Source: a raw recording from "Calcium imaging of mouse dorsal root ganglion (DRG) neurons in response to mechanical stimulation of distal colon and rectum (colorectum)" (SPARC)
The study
The authors record calcium signals in dorsal root ganglion (DRG) neurons of mice while the attached distal colon and rectum (colorectum) is stimulated mechanically (distension, mucosal shear) and then chemically, to characterise colorectal afferents and locate them across thoracolumbar and lumbosacral ganglia.

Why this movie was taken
It is one of many recordings, covering several ganglia, animals and stimuli. It shows the L6 DRG of a male mouse, 20.7 weeks old, zymosan group, ex vivo and still connected to the colorectum. VGLUT2 sensory neurons express GCaMP6f (brighter when calcium rises); widefield. The file name indicates mucosal shear (fluid flow along the colorectal lining); 'Lyr1' is not explained. Only a small share of a ganglion's neurons serve the colon. Top: fluorescence, reduced in size. Bottom: the same field aligned, each spot's rise over its baseline relative to its surroundings (black none, white 4%), lightly smoothed; it hides field-wide changes and can light up with focus shifts, movement or debris; rings or crescents are probably dust. 175 frames, 0 to 34.8 s, one in 12 kept, so brief events can be missed. Stimulus times and scale are not recorded.

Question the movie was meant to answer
Do any cells in this ganglion change their calcium signal during colorectal mucosal shear, and if so where and when?

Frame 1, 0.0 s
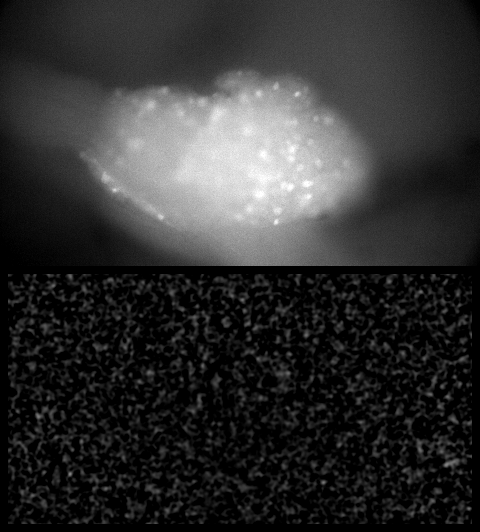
The L6 dorsal root ganglion holds the cell bodies of pseudounipolar sensory neurons, each with one axon branch running to peripheral tissue and another into the spinal cord. Its colorectal afferents, known from other work to travel mainly in the pelvic nerve, end in the gut wall, where some endings sense flow or stroking along the mucosa. Shear would open mechanosensitive channels there, and the resulting spikes would travel to the ganglion and invade the soma, opening voltage-gated calcium channels. GCaMP6f in VGLUT2 neurons would report that entry as a fast brightening that decays over roughly a second once firing stops. Since few L6 neurons serve the colon, any response should be confined to scattered single somata.

At the start the ganglion looks quiet. Many round somata stand out, most densely toward one end and along the upper margin, over a diffuse glow probably from deeper, out-of-focus neurons and axons. Their brightness shows resting fluorescence, set by indicator level, depth and basal calcium, so it does not by itself mean firing. The relative-change map holds only fine speckle, as strong outside the ganglion as within, and no soma rises clearly above it. Whether shear has begun is unknown.

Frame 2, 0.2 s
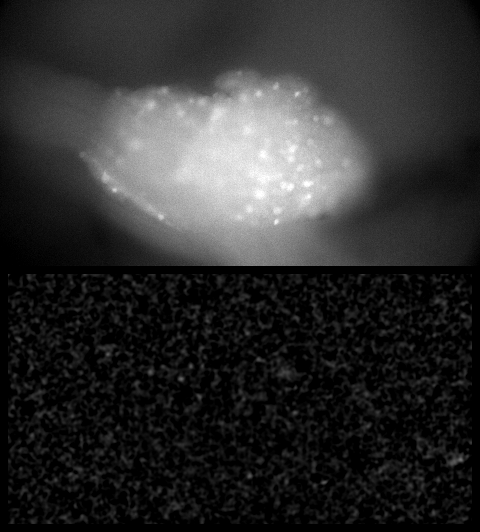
No L6 neuron shows a convincing calcium rise over these 0.2 s. The resting pattern of bright somata is unchanged, and the relative-change map is still mostly speckle.

A few faint points, perhaps 1% above their surroundings, now coincide with already bright somata near the upper margin, and one with a soma near the lower edge. One broader patch, also about 1%, lies over no bright soma just inside the upper margin toward the crowded end; it could be a dim or deep neuron still clearing calcium from earlier firing. GCaMP6f can rise this quickly after a burst of spikes, so weak firing is possible elsewhere too. However, separate somata brightening slightly together would also follow from a small focus shift or movement of the ganglion, which affects sharply outlined cells most, and these points barely exceed the flicker. A real response should grow or persist in a particular soma and then decay over about a second. For now the afferents are best read as at rest, either because shear has not begun or because none of the visible cells has yet been driven to fire enough to detect.

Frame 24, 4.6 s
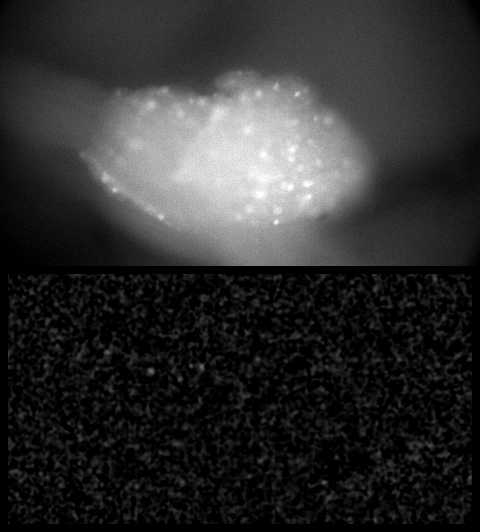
The L6 neurons remain essentially quiet over these four seconds, with no soma showing the fast rise and decay expected from a burst of spikes. The broad patch inside the upper margin, about 1% up at the start, fades into the speckle by about 1.4 s; this is the decay expected of a soma that fired just before the recording, but at this size it is not proof. The other candidates are a few already bright somata along the upper margin, toward the sparser end of the ganglion. They still sit about 1% above their surroundings, including one slightly stronger than before, while the faint point near the lower edge has sunk back into the speckle.

Sustained low-rate firing could hold calcium slightly raised in such cells, but neighbouring somata staying up together, without a clear onset, fits a small focus or position offset at least as well. A hazy patch flickering at the ganglion's nearby edge could also come from slight tissue movement, though the ganglion as a whole stays in place, and another outside the ganglion disappeared at the field edge, so it was not neuronal. If shear is under way, it has not yet driven a clearly detectable response in the sampled frames.

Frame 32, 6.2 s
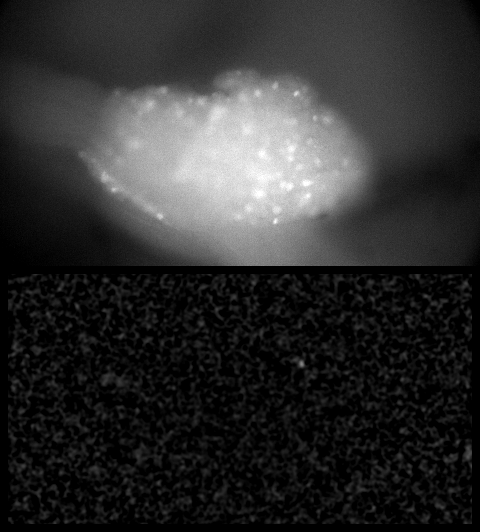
The ganglion is tugged sideways at 5.4–5.6 s, and one L6 neuron then begins to raise its calcium. Until then the tissue has been still; the displacement is abrupt, only a small fraction of a soma's width, and does not reverse. Pull transmitted along the attached nerve when flow enters the gut would do this, so shear has probably just begun, although nothing here reports the flow itself. The faint, shared signals along the upper margin sink into the speckle around the tug, as expected if they came from focus or position rather than firing.

The new point appears on the upper margin, toward the crowded end. It is barely visible at 6.0 s and reaches about 2% above its surroundings at 6.2 s, centred just beside a small, bright soma and not on it. Because it grows after the tug rather than with it, spikes beginning to invade a dim neighbouring soma are the likelier cause. It has been up for only two sampled frames, and some residual movement remains, so it needs to persist before it can be called a response.

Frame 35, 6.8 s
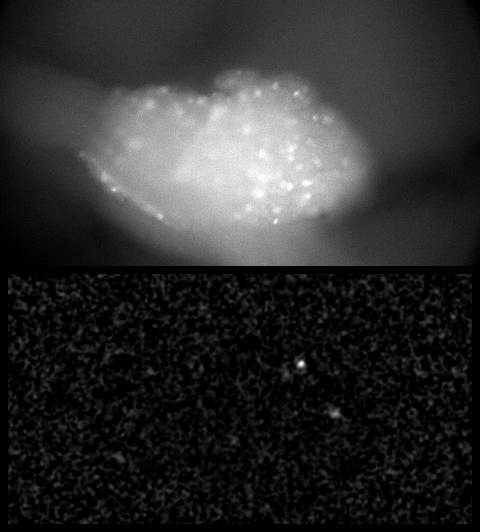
One L6 neuron on the upper margin, toward the crowded end, now shows a convincing calcium rise. Its compact signal strengthened over about 0.6 s, from roughly 2% to the 4% ceiling above its surroundings, while its neighbours stayed largely flat. The faint point at 6.2 s was therefore the start of this rise, since a shift or focus change should also have affected adjacent sharp somata, and the ganglion had already been tugged before it grew. A steady climb suggests repeated spikes invading the soma and admitting calcium faster than it is cleared. The small percentage may understate the change, because widefield glow from deeper tissue dilutes it.

At 6.8 s a second, broader patch appears deeper in the crowded end, about 2% up and over no obviously bright soma. It may be a dim or out-of-focus neuron joining in, but one frame cannot settle that. Shear could have recruited the first cell about half a second after the tug that probably marks its onset; without a record of the flow, spontaneous firing remains possible.

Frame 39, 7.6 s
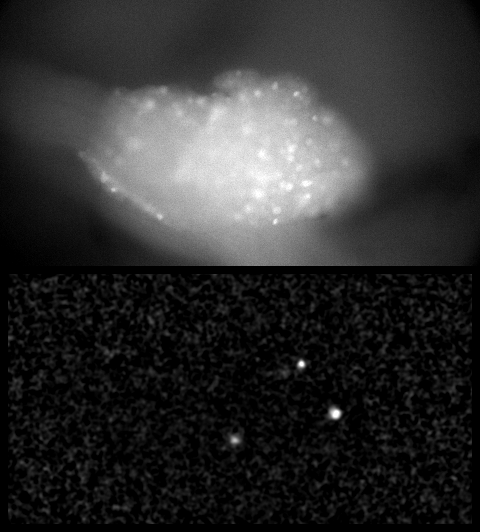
Three L6 neurons now appear active: the first alone, then two more almost together about 0.7 s later. The first, on the upper margin, holds at the 4% ceiling. The patch deeper in the crowded end, uncertain at 6.8 s, climbed steeply to that ceiling by about 7.2 s, so it is very likely a neuron. A third, weaker source in the central glow was already faintly up at 6.8 s and rose more slowly, to about 3%. Neither newcomer coincides with a conspicuous resting soma, so both are probably dim at rest or out of focus.

None has begun to decay, which suggests continued spiking keeps calcium entry ahead of clearance. Two separate cells starting within about 0.2 s of each other, while most sharp neighbours stay flat, argues against movement and suggests a shared drive, plausibly the shear that probably began with the earlier tug on the ganglion. The first cell's lead seems long for conduction differences alone; the endings may differ in threshold or in when flow reaches them. A faint patch beside the first cell, about 1%, remains too weak to call.

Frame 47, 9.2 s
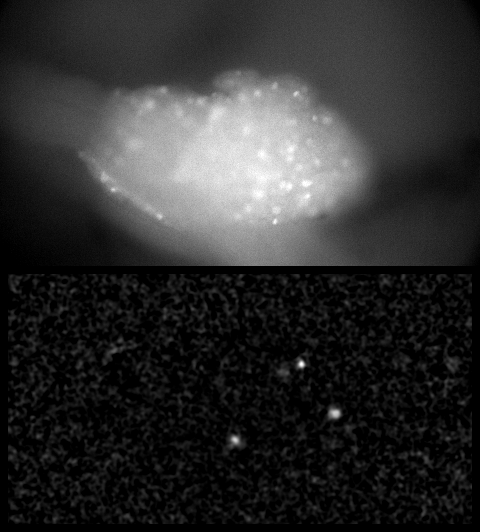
The same three L6 neurons stay active, but their time courses now diverge. The neuron deeper in the crowded end passes its peak: it remains at the 4% ceiling until about 8.2 s, falls to roughly 3% by 8.6 s, then levels off. Complete silence should have let GCaMP6f keep decaying, so its firing has probably slowed to a lower sustained rate, as in an adapting mechanosensitive ending, although slow calcium clearance from the soma could contribute. Meanwhile the central neuron creeps up to about 3%, and the first cell on the upper margin stays high with little loss. Opposite trends in separate cells argue further against a focus shift and suggest each afferent encodes the drive, plausibly shear, differently.

The faint patch beside the first cell, too weak to call earlier, now persists from 7.8 s at 1–1.5%. Broad and diffuse, it is probably a fourth, out-of-focus neuron firing weakly, though scattered light from its active neighbour is possible.

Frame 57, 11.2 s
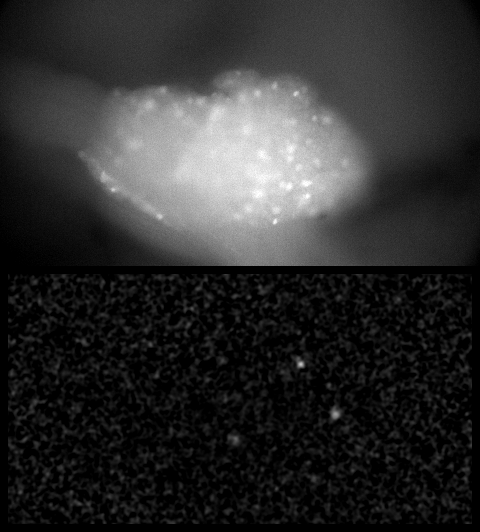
The central L6 neuron is falling silent while the other two keep firing at a reduced, fluctuating level. The central neuron, whose calcium rose most slowly, sinks steadily from about 3% to 1–1.5% above its surroundings. The cell deeper in the crowded end instead rises again to near the 4% ceiling at 9.6–9.8 s, then declines to roughly 2–2.5%. This rebound suggests a renewed burst, so simple adaptation, my reading of its earlier dip, now looks incomplete. The first cell stays high until about 10.2 s, then eases and partly recovers around 11.0 s, which suggests its spiking has slowed a little rather than stopped.

The declines take longer than the roughly one-second decay I expected, consistent with tapering spikes or slow calcium clearance from the soma. The suspected fourth source weakens to about 0.5–0.8% after 10.2 s, while its neighbour is still bright, which makes scattered light less likely. The ganglion remains displaced from its starting position, so if the earlier tug marked the start of flow, flow probably continues and the central cell is adapting to it.

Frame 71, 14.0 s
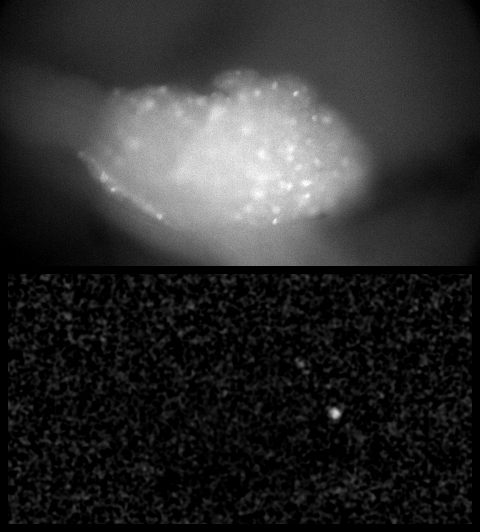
The L6 neuron deeper in the crowded end fires again after nearly falling silent. Its signal declines to near 1% by 13.0–13.4 s, slowed by a small rebound at about 11.8 s, then jumps to roughly 3–4% above its surroundings by 14.0 s. A rise within about 0.4 s fits a fresh burst of spikes driving calcium into the soma. After its earlier rebound near 9.6 s, this cell looks like one that fires in repeated bursts, perhaps as flow or gut-wall contractions deform its ending intermittently, though intrinsic bursting is possible.

The first cell, on the upper margin, does the opposite: it holds at about 2.5–3% until 13.0 s, then drops to about 1% by 13.8 s. A loss of more than half within 0.8 s means its spiking has paused or thinned sharply, although its signal does not reach the speckle. The central neuron sinks into the speckle by about 13 s. A new burst in only one cell shows that shared drive alone does not set the timing. The ganglion has not sprung back from its displaced position, which favours flow still being on.

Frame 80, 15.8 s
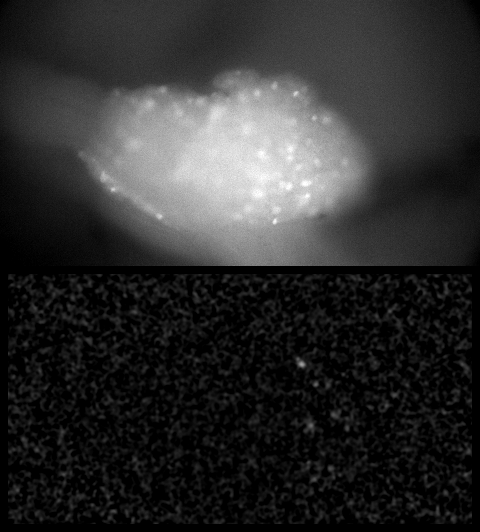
The neuron deeper in the crowded end completes a discrete burst and then probably falls silent. Its calcium signal peaks at the 4% ceiling at 14.2–14.4 s, then falls to about 2% by 15.2 s and about 1% by 15.8 s. This uninterrupted decay, with a time constant near one second, is what GCaMP6f should show once spikes stop; in DRG somata its signal usually returns to baseline in 1–2 s (PMC6513768). The same soma can therefore clear calcium quickly, so its earlier plateau and slow decline more likely reflected continued firing than slow clearance, although longer calcium loading could also slow recovery.

The first cell, on the upper margin, rises again from about 1% to about 2% by 14.4 s and then fluctuates around 1.5–2%. Its pause has ended, and it resumed within about half a second of the other cell's burst, so a common trigger such as a gut-wall movement is possible, but one coincidence cannot show it. Two sharp somata nearby flicker faintly at some of the same moments, yet the ganglion hardly moves, so weak renewed spiking is the likelier cause. A new faint patch within the crowded end at 15.8 s is too brief to call. The two cells' differing courses still argue against a single shared time course.

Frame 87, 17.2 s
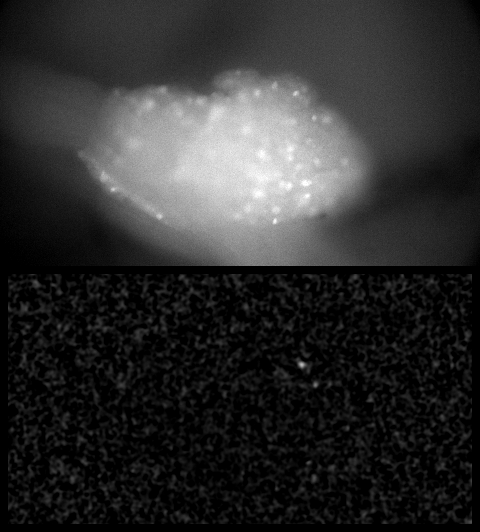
The first L6 neuron, on the upper margin, keeps firing while the rest of the crowded end goes quiet. Its calcium signal holds near 2–2.5% until about 16.4 s, reaches roughly 3% at 16.8–17.0 s, and slips back slightly by 17.2 s. Since this indicator falls within about a second once spikes stop, a level held this long probably needs ongoing spikes, as from a slowly adapting ending, though slow clearance could help.

The new patch in the crowded end persists to about 16.2 s and is lost by 16.8 s, alongside several fainter points nearby. A weak burst is possible, but their shared fade fits slight movement or refocusing better. The first cell strengthens as they vanish, so movement alone is now a weaker explanation for its renewed rise. One sharp neighbour stays about 1% up, too little to call. The previously bursting neuron shows no new burst, so the two remain out of step; whether shear continues is unknown.

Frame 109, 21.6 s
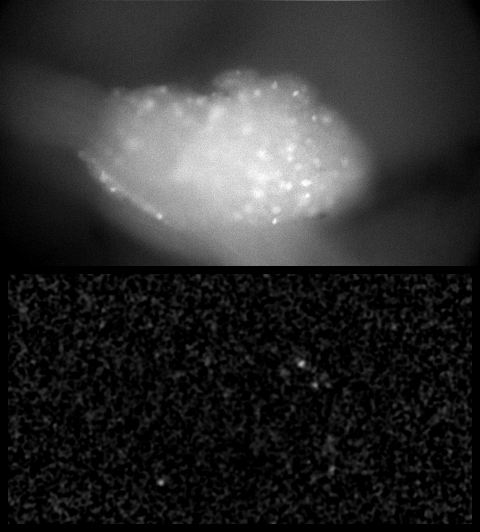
The neuron deep in the crowded end that burst near 14 s fires another discrete burst, in the same place about five seconds later. A small first rise at 18.0–18.4 s dips, then a compact signal of roughly 3–4% builds by 19.2–19.4 s, falls to about 1% by 20.2 s, and is lost in the speckle by 20.8 s. Its decay again takes about a second, as expected when spikes stop. Intermittent drive from gut-wall movement or uneven flow could explain the repeats, as could intrinsic bursting.

The first cell, on the upper margin, keeps its own rhythm: it weakens between about 18.0 and 19.2 s, strengthens to nearly 4% at 20.2–20.8 s, then eases to about 3%. Ongoing but fluctuating spiking is likely. The suspected fourth source beside it is back at about 1% from 17.4 s.

A bright point on the distant lower margin rises between 17.8 and 18.8 s to about 2% and then holds. This is a distinct onset, and the ganglion's position is steady through it. Two sharp somata near the first cell are also slightly raised, but they had been creeping up since before 17 s. The differing onsets make one shared focus change a poor explanation for all of them, yet a local change in focus or position remains possible, and a sustained level without decay is not clear evidence of spiking.

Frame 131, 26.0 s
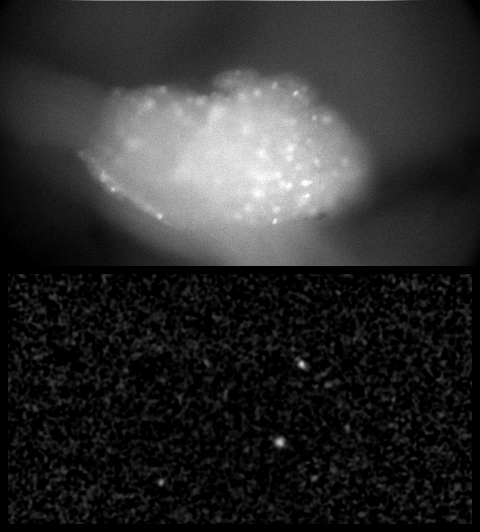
A new L6 neuron, at the inner side of the crowded end nearer the ganglion's centre, enters a sustained calcium rise, while the first cell on the upper margin keeps firing. The new signal is barely above the speckle at 23.6–23.8 s, reaches about 2% at 24.6 s, and climbs to roughly 3% by 26.0 s without decaying. Spikes are probably still delivering calcium faster than the soma clears it. It lies well away from both the repeatedly bursting cell, which stays silent, and the earlier central neuron, so it is a separate, newly recruited cell. Its climb over about two seconds is slower than theirs, which suggests a gradually building drive or a slow rise in excitability rather than a sudden push on its ending.

The first cell stays near 3–4% throughout, fitting a tonic discharge. The suspected fourth source beside it fades between 23.0 and 23.8 s without a matching drop in the first cell, again arguing against scattered light. The lower-margin point stays about 2% up while the sharp neighbours weaken, so a shared focus change explains it less well, but its flat course still gives no clear sign of spiking.

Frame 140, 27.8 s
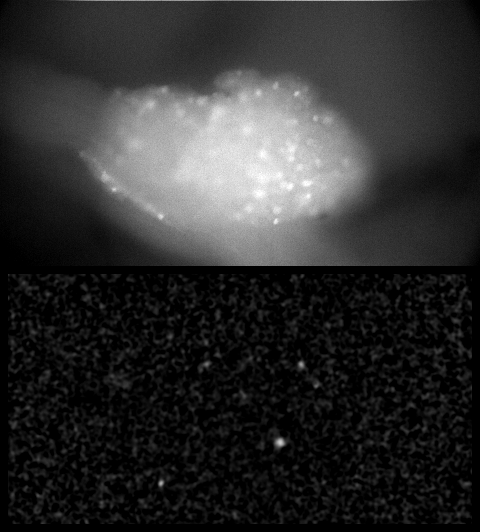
The ganglion springs back most of the way to its starting position at 27.4–27.6 s, and the first cell, on the upper margin, begins to lose calcium. It had held near 3% until 27.4 s and eases to about 2–2.5% by 27.8 s, probably as its firing slows. If the displacement since about 5.5 s was the pull of flow through the attached gut, this release probably marks the end of shear; the cell's decline beginning as the tissue relaxes fits an ending held active by the flow. Movement could exaggerate the first step of the fall.

The late-recruited neuron nearer the centre instead settles into a prolonged discharge. It stays at roughly 3% throughout these 1.8 s, with no decay through the release, so spikes are probably still feeding calcium into its soma from a source other than ongoing flow, such as residual wall tension or intrinsic firing.

Several faint, sharp signals change with the release: some in the crowded end vanish and others appear in the sparser end and along the upper margin. They fit movement better than recruitment. The lower-margin point strengthens only slightly and remains ambiguous.

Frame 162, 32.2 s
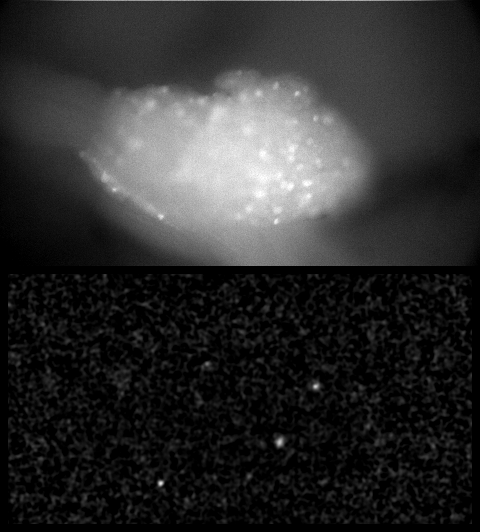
The first L6 neuron, on the upper margin, has stopped firing. Its signal falls smoothly from about 2–2.5% to the speckle by about 29.0 s and does not return by 32.2 s, its longest detectable silence since it was recruited. The fall spans about 1.5 s, with a time constant a little under a second, which fits GCaMP6f decay once spikes cease; the ganglion's abrupt release took less than half a second, so movement alone cannot account for it. Falling silent as the release occurs supports shear, probably ending then, as what had kept this cell firing.

The late-recruited neuron nearer the centre keeps discharging at 3–4%, even strengthening slightly before easing by 32.2 s. Continued activity in one cell after the other has gone silent suggests different drive at their endings, after-discharge, or intrinsic firing.

A sharp soma near the first cell climbs slowly from about 1% to 3%. It may be a newly recruited tonic afferent. The lower-margin point also strengthens gradually, but nearly all other sharp somata, including equally crisp ones, do not, so a focus drift shared by the whole ganglion fits poorly; a local one remains possible. A flickering signal at a soma's edge on the sparser upper margin grew after the release and fits displacement better.

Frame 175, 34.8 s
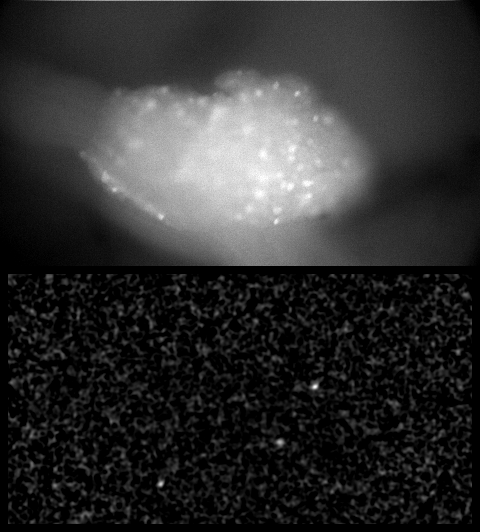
The late-recruited L6 neuron nearer the centre keeps discharging to the end of the recording, but probably more weakly. It falls unevenly from about 3% to roughly 2–2.5% above its surroundings, far slower than the one-second decays seen in the other cells when they stopped, so some spiking likely continues as its drive wanes. The last step is less certain because the speckle also coarsens at 34.8 s. The first cell stays silent, nearly six seconds after its signal was lost, and the ganglion stays close to its starting position.

The sharp soma near the first cell holds about 3% without decaying. Tonic firing is possible, but its signal sits slightly off-centre in some frames, and the lower-margin point, also persistent, dips briefly at 33.4 s. Position or local focus offset therefore remains a serious alternative for both.

Overall, a few neurons clearly changed calcium from about 6 s, each with its own time course. The first three were recruited within about 1.5 s of the tug on the ganglion, and the most sustained of them fell silent when it was released. That timing makes mucosal shear the probable drive for them; the late neuron, which outlasted the release, could be firing spontaneously.

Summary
The L6 ganglion contains sensory somata whose peripheral axons can serve the colorectum. Spikes set off by mechanosensitive channels in the gut wall would invade the soma and admit calcium, which GCaMP6f reports. The ganglion was largely quiet until it was tugged sideways at 5.4–5.6 s. A neuron on the upper margin rose from 6.0 s, and a deeper one and a central one joined almost together at about 6.7 s. The marginal cell fired with fluctuations until the ganglion sprang back at 27.4–27.6 s, then fell silent by about 29 s. The deeper cell was active from 6.7 s, faded by about 13 s, and burst again around 13.6–15.5 s and 18–20 s. The central one faded by about 13 s. A fourth clear neuron, between the centre and the crowded end, switched on slowly from about 23.7 s and was still active at the end; its position separates it from both the burster and the central cell. A weaker, diffuse source beside the marginal cell was probably another neuron.

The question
Yes. At least four neurons changed their calcium signal, at the places and times above, while most sharp somata stayed flat. Independent rises and falls in fixed places, with decays of about a second, fit neuronal firing and not movement. The stimulus was not recorded, but the tug and release probably mark flow starting and stopping. The other recordings examined, three from this ganglion and one from another animal, also begin to shift at about 4.5–5 s. In a second shear recording of this ganglion the same marginal, deeper and central cells rise at 5.0–5.5 s, soon after its own displacement. Repetition at the same delay makes spontaneous firing an unlikely explanation for these three, although a pull on the nerve itself could contribute. The late neuron neither began nor stopped with the displacement and rose only weakly in the second run, so its link to shear is unproven. The sharp soma near the marginal cell and the lower-margin point remain ambiguous.

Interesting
1. The three early cells encode the same probable stimulus differently: the marginal one fires for nearly its whole duration, the deeper one in separate bursts, and the central one only early. I am confident that the time courses differ, but not of the cause, which could be adaptation or different local forces. Repeated timed shear steps, with gut motility filmed and then blocked, would separate these.

2. All three also become active in a recording of this ganglion labelled as probable distension, the marginal one in four main bouts. Afferents answering both shear and distension are classed as muscular-mucosal, about 18% of L6 colorectal afferents in earlier work with a similar preparation (PMC6513768). The match is suggestive, since flow may also stretch the wall; recording luminal pressure during shear would test it.

3. The clearest early responders are not the brightest resting somata: the marginal signal lies on a dim cell beside a bright one, and the deeper and central ones lie over none. Resting brightness may mark indicator level or raised basal calcium rather than gut input. I am moderately sure, since depth and blur also dim cells. Confocal imaging with retrograde colorectal tracing would test it.

4. The late discharge begins about 18 s after the tug and outlasts the release by at least 7 s. It could reflect slow indirect activation, such as mediators released by the mucosa, or ongoing excitability. This is a guess. Longer unstimulated recordings, purinergic antagonists during shear, and comparison with untreated mice would help.

